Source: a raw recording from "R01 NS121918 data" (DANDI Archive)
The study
The archive describes raw calcium imaging from freely moving animals. Mice explored a maze, in sessions labelled before or after a manipulation; neither the manipulation nor the research question is stated, and no position or behaviour data come with the movies.

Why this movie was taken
It is one recording of the collection, a 'pre manipulation' session from an adult male mouse (subject 793, P172D). Dorsal CA1 of the hippocampus was filmed with a head-mounted one-photon miniscope; GCaMP6s brightens as calcium rises in active cells. Left: fluorescence at fixed contrast, with a dark rim at the edge of the optical field. Right: the same field as local dF/F against each pixel's clip median, diffuse background subtracted, lightly smoothed, dim pixels damped, from -0.5% (black) to +9.5% (white). Brain motion can outline vessels there, and faint concentric rings are an artefact. The 300 frames (0 to 59.8 s, assuming 25 Hz, which is uncertain) come from raw frames 13362-14861 of 55480, 5 averaged per frame, binned 2x2. No motion or bleaching correction was made; scale is not recorded, and the picture may be rotated or mirrored. The excerpt was not chosen for its content. No stimulus time is given.

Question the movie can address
Where and when does local fluorescence change across the field during maze exploration, and which changes look like cell activity rather than brain motion?

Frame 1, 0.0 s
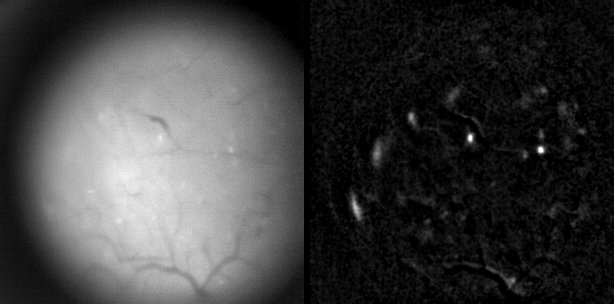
Dorsal CA1 is at work here as a sparse spatial code: as a mouse explores, each pyramidal neuron stays silent most of the time and fires in brief bursts, many of them at particular places. Each burst opens voltage-gated calcium channels, and the calcium binds GCaMP6s, which brightens within a few hundred milliseconds and fades over a second or more, so the signal is a slow trace of spiking. Interneurons share the layer, though the labelled cell types are not stated. Blood vessels supply the tissue and absorb light, so they appear as dark branches. With no position data, the movie can show which cells become active and when, but not what they encode.

At the start, only a few cells are well above their median calcium. Two compact, soma-like spots, one beside the short thick vessel and one along its thin branch, are bright in both views, probably caught during or just after bursts. Softer elongated patches toward the lens edge may be active cells stretched by the optics or lying out of focus. Other bright spots in the raw view barely register in dF/F, so those cells are near their usual level. Paired light and dark edges along the vessels indicate the brain is slightly displaced, not vascular activity.

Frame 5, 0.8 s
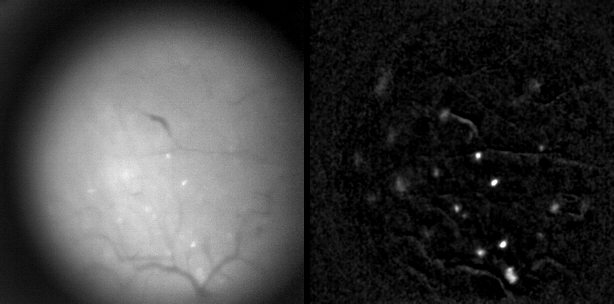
CA1 activity passes from one small set of neurons to another, as expected of a sparse code in which different cells fire in turn. The cell beside the short thick vessel fades in place while a separate neuron just below, on the thin vessel, lights up. Both are visible midway, so this is a handover and not one cell shifting. The cell farther along the thin branch also dims, probably as its burst ends and calcium is cleared.

A central neuron jumps to strong signal by 0.2 s and stays bright. Three more flare near the vessel fork by 0.4 s, and the one at the fork later broadens into a lobed patch, perhaps a neighbour joining in. Such near-coincident firing could reflect overlapping place fields or a brief population burst; the movie cannot distinguish these. The fades are quick for GCaMP6s, so the uncertain frame rate may compress time. Vessel edges change contrast together, marking a small brain shift.

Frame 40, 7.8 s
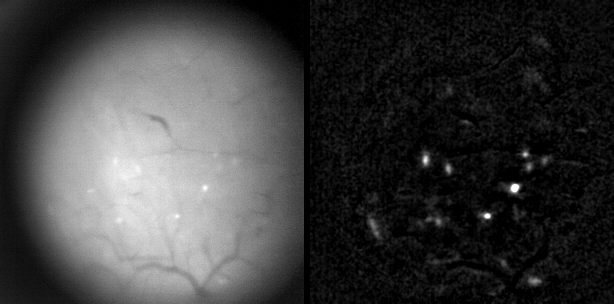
CA1 brings back part of its earlier active set and then switches to another, which fits neurons that fire repeatedly but only under particular conditions. By 2.0 s the early neurons have dimmed and a different central cell is bright; by 3.2 s the field is mostly quiet. At 4.4 s the thin-vessel neuron and the first central neuron are bright again. By 5.4 s the thin-vessel cell is still strong, beside a newly active neighbour and another strong cell, while the central one is fading. Almost all are quiet at 6.6 s, and at 7.8 s mostly different neurons are active.

The returning cells may share inputs, overlapping place fields or a network burst. Brain movement alone is a poor explanation: vessel edges look similar at 0.8, 3.2 and 5.4 s, yet these cells are bright only at the first and last, and at 4.4 s they stand out as compact spots amid field-wide streaks that do mark movement. Focus shifts could still contribute.

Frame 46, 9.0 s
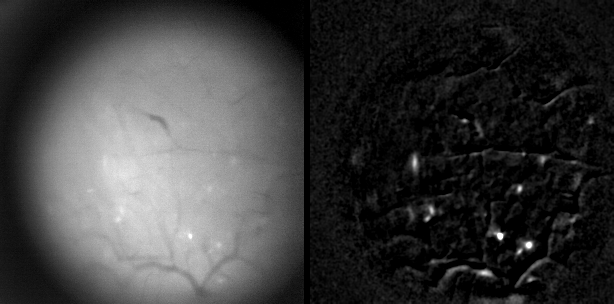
CA1 hands activity to another set of neurons, again in sequence: two cells outlast most of their 7.8 s companions, then give way to neurons between the branches of the large vessel. The central cell stays strong through 8.4 s and is almost gone by 8.8 s. The stronger cell to its side fades by 8.6 s, and the spot near that site afterwards is slightly offset, so it may be a neighbour.

Near the fork, one neuron appears at 8.6 s, an adjacent one joins at 8.8 s, and by 9.0 s the second dominates. Another cell nearby climbs from faint to very bright over the same frames. Such close succession could mean neighbouring cells with different firing conditions, as CA1 place fields are not known to follow a strict anatomical map. On the opposite side of the field, successive spots occupy different positions, probably separate cells.

The growing outlines along the vessels, including the bright band beside the fork, mark displacement; the compact spots rise and fall independently of one another, which favours calcium activity.

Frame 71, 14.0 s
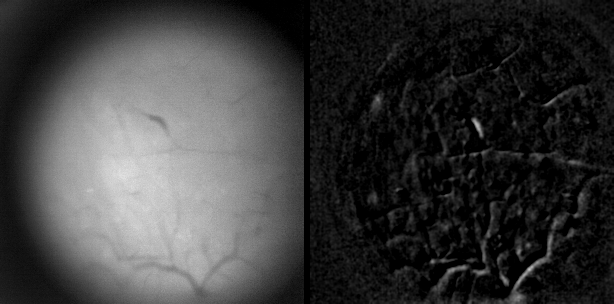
CA1 lets most of its 9.0 s set fall silent, while a handful of neurons burst together twice more before the field goes quiet. The dominant cell of the pair near the fork, its very bright neighbour and two adjacent cells farther up are all dim at 10.4 s, bright by 10.8 s, weaker by 11.6 s and bright again at 12.2 to 12.4 s. They differ in strength: the cell near the fork returns almost as strongly each time, whereas its neighbour falls from round to round and is weak by 12.4 s. Such shared timing suggests common drive, perhaps brief population bursts. In other work, groups of CA1 pyramidal cells fire synchronously during both immobility and locomotion [PMC12517686].

From 9.8 s the vessel outlines stay nearly constant, so the brain probably holds one displaced position. The bright streak along the short thick vessel belongs to that shift, but the cells' changes do not follow it, although small focus changes could add to the common rise. By 14.0 s only weak signals remain, including a soft, probably out-of-focus patch near the lens edge. Whether the lull reflects place or behavioural state cannot be told.

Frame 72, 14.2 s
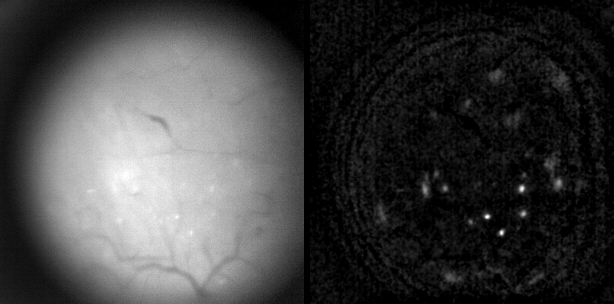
CA1 now appears to have many neurons above their usual calcium at once, but this jump is not clean evidence of a population burst. Within one frame, the vessel outlines that had persisted since 9.8 s almost vanish, the whole raw field brightens by about 13%, and about ten spots appear. The tissue has probably returned to its usual position or focal depth, revealing cells that were poorly imaged before. The brightening is nearly even across the field, which a small shift would not produce, so an illumination change or a skipped stretch of recording may have coincided.

One spot below the central glow supports the return: it is faint at 14.0 s and clear now, yet barely registers in dF/F, so that neuron is near its normal level and had been under-imaged. The strongest compact spots, between the large vessel's branches and farther up the field, do exceed their medians and so probably mark recently active neurons. When their bursts began cannot be read from this frame.

The 14.0 s lull may therefore partly reflect displacement or defocus, but cells were bright at 12.4 s under the same outlines, so much of it is probably real.

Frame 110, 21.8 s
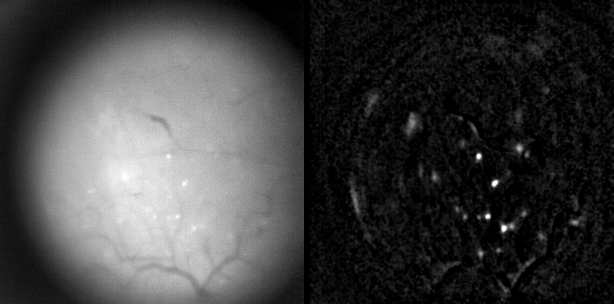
CA1 brings much of the same ensemble back within four seconds, a sign that certain neurons tend to be active together. Before that it recruits one of its largest groups so far: from 16.4 to 17.2 s about ten neurons are active, around the short thick vessel and between the large vessel's branches, with one close to the fork very bright at 16.8 s. At 18.0 s the thin-vessel neuron, a cell below it and several between the branches are bright together. By 19.2 s most have faded. At 21.2 to 21.8 s at least five reappear at matching positions, with slightly different timing and joined by a few neighbours. Two probably also contributed at 14.2 s.

Other neurons fill the gap. A second cell near the fork leads at 19.2 s. At 20.2 s the far thin-branch cell from 0.0 s gives the strongest signal so far, then fades through 20.6 s, consistent with a large burst followed by calcium clearance.

Shared input, overlapping place fields or a recurring network burst could explain the return. Vessel outlines are similar at 18.0 and 21.8 s, so a matching focal position may help reveal this set. But 16.8 s shows similar outlines with largely different cells, so movement alone explains it poorly. The streaks at 15.4 and 20.6 s do mark displacement.

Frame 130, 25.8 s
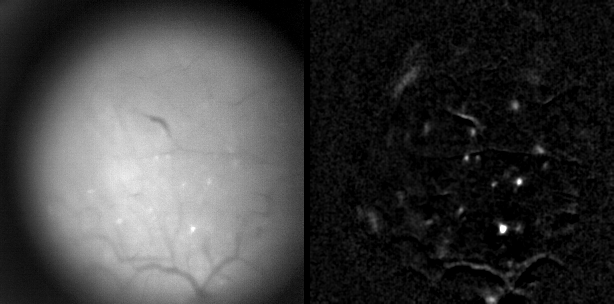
CA1 breaks up the group that was active at 21.8 s. Its members return one at a time, which weakens my earlier reading that they form a tight ensemble. By 22.4 s only the central neuron and one between the large vessel's branches remain strong. A different central neuron, the strongest cell of 7.8 s, then outshines them at 22.8 s and still leads at 23.2 s. The thin-vessel cell returns at 23.2 s, weaker than the neighbour beside it, while another group member is bright at 23.8 s. These cells probably share some inputs but also have separate conditions for firing.

The neuron between the branches is undetectable at 23.2 and 23.8 s, bright at 24.4 s, dim at 25.2 s and dominant at 25.8 s, which suggests repeated bursts. Other cells appear briefly between these, including several near the fork at 24.4 s and a bright pair above the thin vessel at 25.2 s.

Vessel outlines mark renewed displacement at 25.8 s, but that neuron was also bright under different outlines, favouring real activity. The spot against the short thick vessel at 24.4 s is less certain, because it merges with a displaced vessel edge.

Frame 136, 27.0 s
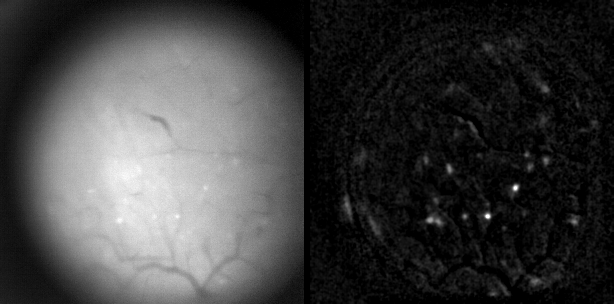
CA1 replaces nearly all of its active neurons in about a second, but the brain moves at the same time. The cell between the large vessel's branches holds through 26.0 s, weakens by 26.2 s, before the vessel outlines change, and is undetectable by 26.6 s, so its burst probably ended and calcium was cleared. Two cells nearer the other branch brighten together at 26.0 s. Another, in the bright central tissue, appears at 26.2 s, dominates at 26.4 s and is gone by 26.8 s, fast for GCaMP6s.

The vessel outlines fade from 26.4 s and reverse contrast by 27.0 s, suggesting the tissue passed through its usual position and moved the opposite way. Refocusing could exaggerate the 26.4 s peak or hasten some losses. However, a newly strong neuron between the branches and a spot toward the centre rise separately by 27.0 s. The latter is offset from the 25.8 s cell by more than the vessels moved, so it is probably a neighbour.

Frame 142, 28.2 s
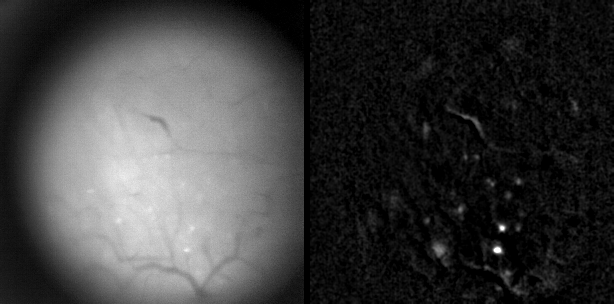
CA1 moves its strongest activity to two neighbouring neurons between the large vessel's branches, and a brief return to the usual position makes this convincing. The one nearer the centre lies at the site that dominated at 25.8 s. It flares again at 27.2 s, as the previously dominant neuron weakens, is only faint by 27.6 s, then recovers by 28.0 s and is very bright at 28.2 s, consistent with two further bursts of the same cell. Its partner nearer the fork is clear by 27.8 s and becomes the strongest cell at 28.2 s. At 28.0 s the vessel outlines almost vanish, yet both cells stand above their medians, so displacement cannot account for them, though it may inflate the 28.2 s peak.

Another cell close to the fork is bright at 27.2 and 27.4 s and lost by 27.6 s, while vessel outlines stay similar from 27.4 s, favouring a short burst. The outlined structures change orientation at 27.8 s and return at 28.2 s, so the tissue is shifting in different directions, probably with head movement.

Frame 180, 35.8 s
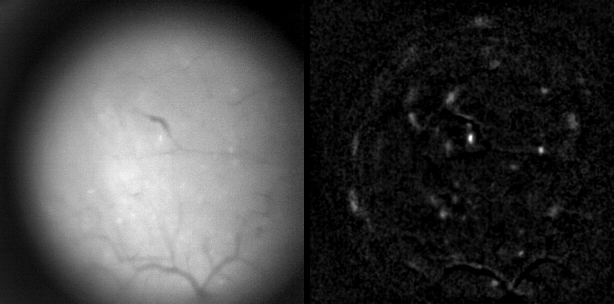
CA1 passes activity across the field in brief turns, ending with neurons around the short thick vessel and its thin branch instead of the earlier group between the large vessel's branches. The two neurons dominant at 28.2 s are no longer prominent by 29.4 s, when a separate neighbour and several central cells are active. At 30.8 s vessel outlines nearly vanish, yet scattered compact spots remain, including one beside the short thick vessel that was very bright at 30.6 s, so displacement cannot explain them.

Two central neurons flare at 32.0 s, and the brighter is only faint by 33.2 s, consistent with a short strong burst. A cell in the bright central tissue appears at 29.4 and 33.2 s but not at 30.8 or 32.0 s. It probably bursts twice, though similar outlines at both times mean that movement could help reveal it. From 33.4 to 35.0 s another central neuron dominates, with a cell on the thin vessel and one near the fork; the first two were also bright together at 23.2 s.

By 35.8 s, cells beneath the short thick vessel and far along its thin branch stand out, at the sites of the 0.0 s pair, so they are probably the same neurons. The soft arcs toward the lens edge more likely reflect displacement or defocus than bursts.

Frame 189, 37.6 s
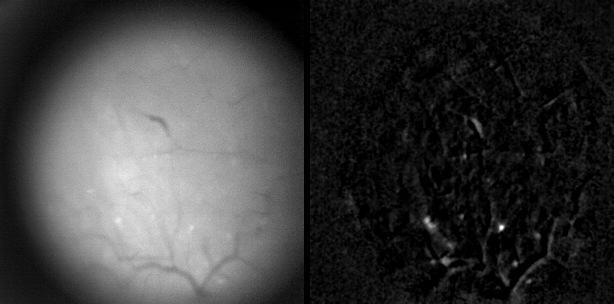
CA1 passes its strongest activity through three neurons in turn, each nearer the fork of the large vessel, with several others active alongside. The pair around the short thick vessel and its thin branch is nearly gone by 36.0 s as a central neuron flares. That neuron stays strong at 36.4 s but is lost by 36.8 s, when a second dominates; the second weakens by 37.2 s as a third appears beside it and persists to 37.6 s. These are separate sites, so this is a relay of bursts, perhaps driven by changing place or internal sequence drive.

A neuron near the fork also peaks sharply at 37.2 s and is faint by 37.6 s. Vessel outlines are similar at 35.8, 36.0 and 37.2 s, yet the dominant cells differ, favouring real activity. At 36.8 and 37.6 s the tissue is displaced sideways in opposite directions, so brightness then is less secure, but the second cell is still visible at 37.2 s and the third spans 37.2 to 37.6 s. The abrupt losses are fast for GCaMP6s, so defocus or compressed timing may contribute. The smeared patch in the bright tissue at 37.6 s is ambiguous, as displacement could draw it out.

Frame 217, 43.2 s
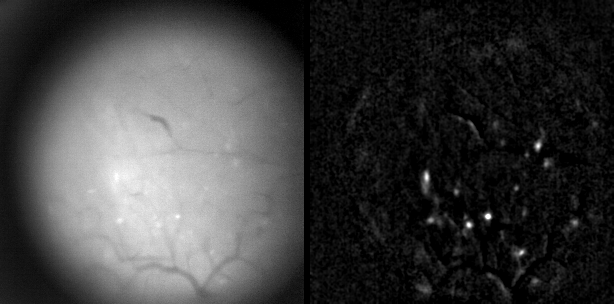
CA1 keeps rotating through short bursts, then ends with about ten neurons active at once. The 37.6 s cells are gone by 38.6 s, when a neuron along the thin vessel leads. By 39.4 s a very bright cell in the central tissue takes over, and it is lost by 40.4 s. At that point cells beneath the short thick vessel and far along its thin branch light up together at the sites of the 0.0 and 35.8 s pairs. This third clear pairing hints at shared input.

Two central neurons then flicker together. Both are bright at 41.2 to 41.4 s, both are nearly lost at 41.8 s, and both are back at 42.0 to 42.2 s, which fits two bursts under common drive better than a slow build-up of calcium. One is gone by 42.6 s. At 43.0 s a very bright cell flares at or just beside the site of the other, together with a neighbour. Vessel outlines are similar at 37.6, 38.6 and 41.4 s with different dominant cells, favouring real firing.

At 43.2 s most outlines weaken, so a return toward the usual position may help reveal the larger group. The elongated central spot could be two adjacent cells.

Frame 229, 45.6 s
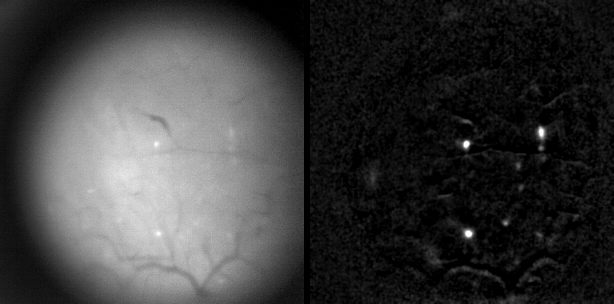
CA1 drops the 43.2 s group and passes its strongest activity to a few neurons at a time. Vessel outlines are weaker still at 44.0 s, yet the two brightest 43.2 s cells are missing, which supports a real end to their bursts. Several companions, including the pair by the thin vessel, do recover after fading at 43.6 s, so focus shifts may have hidden them briefly.

A neuron below the short thick vessel is bright at 44.4 and 44.8 s despite a clear change in the outlines, then only faint by 45.2 s, consistent with one burst and calcium clearance. Two adjacent central cells and the far thin-branch cell lead at 45.2 s. That thin-branch cell belongs to the 0.0, 35.8 and 40.4 s pair, but it now bursts without its partner, so the two are not locked together. By 45.6 s, neighbours take over at two sites: one nearer the short thick vessel, another just across the thin vessel from the 45.2 s cell. Both offsets exceed the vessel shift, and neither site matches the recurring pair, so these are probably four separate neurons. A strong neuron also appears nearer the large vessel's branches.

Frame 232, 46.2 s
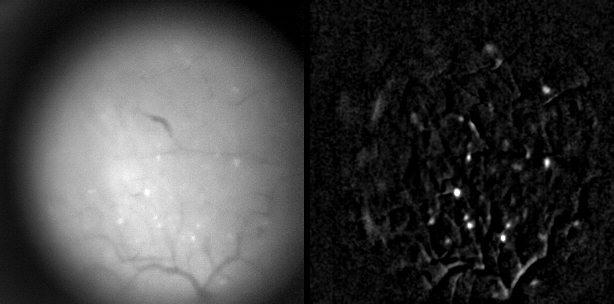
CA1 ends the 45.6 s bursts and shifts its activity to neighbouring neurons, with part of the handover coming before the brain moves. By 45.8 s, under similar vessel outlines, the strong cell nearer the fork has dropped sharply and the thin-vessel cell has begun to dim, while a neuron across the thin vessel starts climbing toward its 46.2 s peak, consistent with calcium building up over repeated spikes. The cell below the short thick vessel holds until 45.8 s, then fades along with its distant partner, so the pair separates only slightly in time.

At 46.0 s the outlines change orientation, marking sideways displacement. A central neuron appears then and persists, and a neighbour of the dimmed 45.6 s cell flares at a site already faint at 45.8 s. Another neuron nearer the fork appears only at 46.2 s. These are probably real bursts, as several cells hold position while others come and go, but the shift may sharpen them. The elongated streaks follow vessel edges and are not activity.

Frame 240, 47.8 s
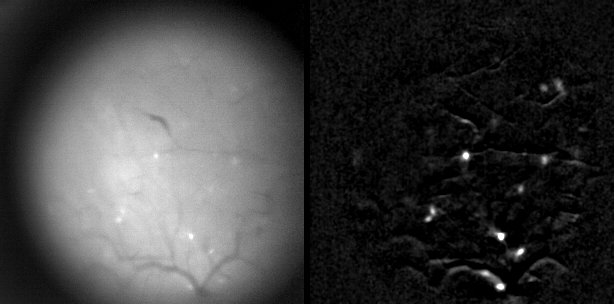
CA1 drops most of the 46.2 s group and passes strong activity through several neurons in turn. Nearly all of those cells dim by 46.4 s while the vessel outlines keep their orientation. A neuron between the large vessel's branches then flares and is gone by 46.8 s. Next, a central neuron in the bright tissue becomes very bright at 46.8 s and fades in place through 47.2 s, consistent with a burst followed by calcium clearance. Two adjacent cells between the branches appear at 47.0 s; one strengthens at 47.2 s, and both are lost by 47.6 s.

By then the outlines have changed orientation, so the tissue has moved in a different direction. Two neurons near the fork stand out, and the second strengthens by 47.8 s. A neuron on the thin vessel below the short thick one also lights up abruptly at 47.8 s, alongside a weaker distant companion. Their sites differ from the pair seen at 0.0, 35.8 and 40.4 s, so this is another combination of cells. The shift could exaggerate both, as they lie on a displaced vessel edge. The spot against the vessel at the fork needs the same caution, but it is far brighter and more compact than the edge beside it, so it is probably a cell.

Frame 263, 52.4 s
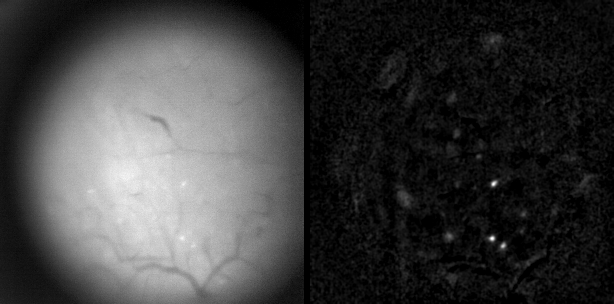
CA1 keeps cycling through small sets of neurons and ends with three compact cells standing out near the usual brain position. The thin-vessel neuron dims in place by 48.6 s and is lost by 49.4 s, although the vessel outlines keep their orientation. That favours calcium clearance after a real burst, easing my doubt at 47.8 s; its distant companion drops out earlier.

Near the fork, one neuron climbs from 48.6 to 49.4 s while another between the branches takes the lead. At 50.0 s the outlines turn sideways, so spots there are harder to assign. By 50.8 s a different cell between the branches dominates, alongside a central pair, and by 51.6 s all three have given way to other central neurons.

Outlines almost vanish at 51.6 and 52.4 s, yet the active cells differ, so displacement is a weak explanation. One of the final trio matches the leading site at 49.4 s, probably that neuron bursting again beside a new neighbour. The soft outer patches are probably out-of-focus signal.

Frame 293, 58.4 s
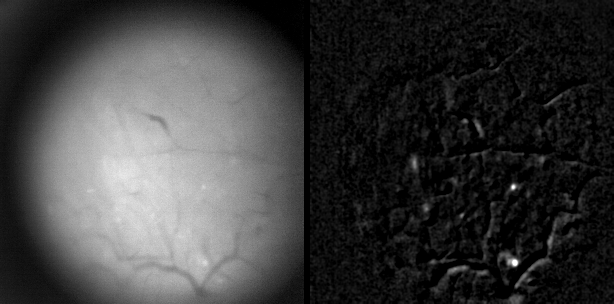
CA1 calls back a small group of neurons within three seconds, and in a similar order, while most others take brief turns. The central cell of the 52.4 s trio peaks at 53.0 s beside another cell nearer the bright tissue. As they fade at 53.4 s, a pair between the centre and the large vessel's branches appears with a cell outside the fork. The pair is undetectable at 54.4 and 55.4 s. The first two cells are bright again at 56.0 s, and by 56.4 s the pair and the cell outside the fork return. The pair also led the 43.2 s group. Vessel outlines are faint at the first appearance and strong at the second, so a shared focal position does not explain the match; common input, overlapping place fields or an internally driven sequence could.

In between, the cells beneath the short thick vessel and far along its thin branch light up together at 54.6 s, the fourth clear pairing at these sites.

By 57.4 s a more scattered set is active, including a neuron at the thin vessel. At 58.4 s a central cell and a very bright neuron near the fork dominate, but the tissue is now displaced opposite to 56.4 s, so movement may affect which cells show. The haze beside the latter neuron could be a neighbour or out-of-focus signal.

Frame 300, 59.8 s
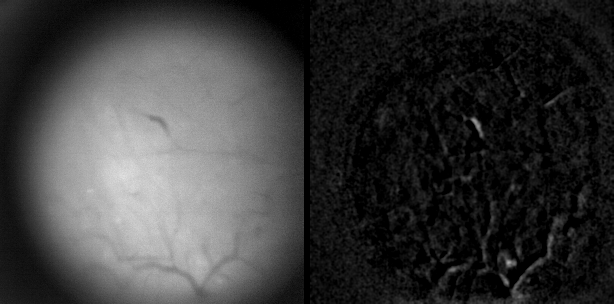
CA1 hands activity from the 58.4 s cells to neurons along the thin vessel, and the recording then ends in an apparent lull that is probably partly defocus. The neuron near the fork and the central cell dim in place by 58.8 s under similar vessel outlines, consistent with ending bursts. Two neighbours far along the thin vessel brighten at 58.6 s; the outer one fades while the inner strengthens to 59.2 s, then declines through 59.6 s, like calcium building up and clearing.

Displacement complicates the rest. At 59.2 s the outlines nearly vanish, and a neuron on the thin vessel below the short thick one flares while the central and near-fork cells disappear. At 59.4 s the outlines return, that neuron is faint, and both missing cells reappear weakly. Swings this fast suggest that focus changes which cells are visible, although the flare probably includes real firing.

By 59.8 s the raw vessels are softer and only a weak patch near the fork remains, so silence across CA1 cannot be inferred.

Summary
Dorsal CA1 represents experience with a sparse code: most neurons are quiet while a few fire bursts, whose calcium GCaMP6s reports as brief brightening. Here a changing handful of compact, soma-like spots brightened and faded throughout. Two neurons near the short thick vessel and its thin branch led at 0.0 s, and activity then passed among other cells, mostly central or between the large vessel's branches. About ten cells were bright together at 16.4 to 17.2 s and again at 43.2 s, and the strongest single transient came from the far thin-branch cell at 20.2 s. Some cells returned: a group at 18.0 s partly reappeared at 21.8 s, then its members returned separately by 25.8 s. Two neighbours between the branches peaked at 28.2 s, and a three-cell relay ran from 36.0 to 37.6 s. A pair that led at 43.2 s came back at 53.4 and 56.4 s, the last two times after the same two cells. Brain displacement and refocusing recurred, notably at 14.2, 27.0 and 59.2 s, so the apparent lulls at 14.0 and 59.8 s do not establish silence.

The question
Partly answered. Local fluorescence changed throughout the minute, mainly in compact spots in the centre, between the large vessel's branches and along the thin vessel. Cell activity is the best reading where spots change independently of the vessel outlines while these stay similar (9.8–13.2, 45.6–45.8, 58.4–58.8 s; also 36.0 against 37.2 s) or stand out when outlines nearly vanish (28.0, 51.6, 52.4 s). Paired vessel edges and streaks (46.2, 59.8 s) mark displacement, which is small, at most about two pixels and less than a soma's width. Abrupt field-wide changes mix activity with refocusing (59.2 s); the even 13% brightening at 14.2 s may also reflect illumination or a gap in the recording. Soft peripheral patches remain ambiguous. Without position data, motion correction or a certain frame rate, the movie cannot link activity to maze location or give firm kinetics.

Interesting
1. Two distant cells, beneath the short thick vessel and far along its thin branch, brightened together at 0.0, 35.8, 40.4 and 54.6 s. The first had no clear burst without the second, whereas the second also burst alone, as at 20.2 and 45.2 s. They could share input or have overlapping place fields. Tissue position was similar in the first three pairings but not the fourth. Confidence is moderate, as the pair was picked out afterwards from many cells. Motion-corrected cell extraction, shuffled correlations across the full session and position tracking would test this.

2. Four neurons between the large vessel's branches and the centre brightened together at about 10.8 and 12.3 s while the tissue held one position, and another between the branches burst at 24.4, 25.8, 27.2 and 28.2 s. Repeated bursts could reflect lingering in a place field or state-dependent network events. Confidence is moderate for repeated bursts, low for any rhythm. Verified timing, speed tracking and simultaneous local field potentials could separate these.

3. A few spots toward one side stayed bright in the raw view, including at 0.0 and 28.2 s, with little dF/F. They may be tonically active interneurons, strongly expressing or unhealthy cells. Confidence in the cause is low; a longer baseline and post-hoc histology with cell-type markers would help.

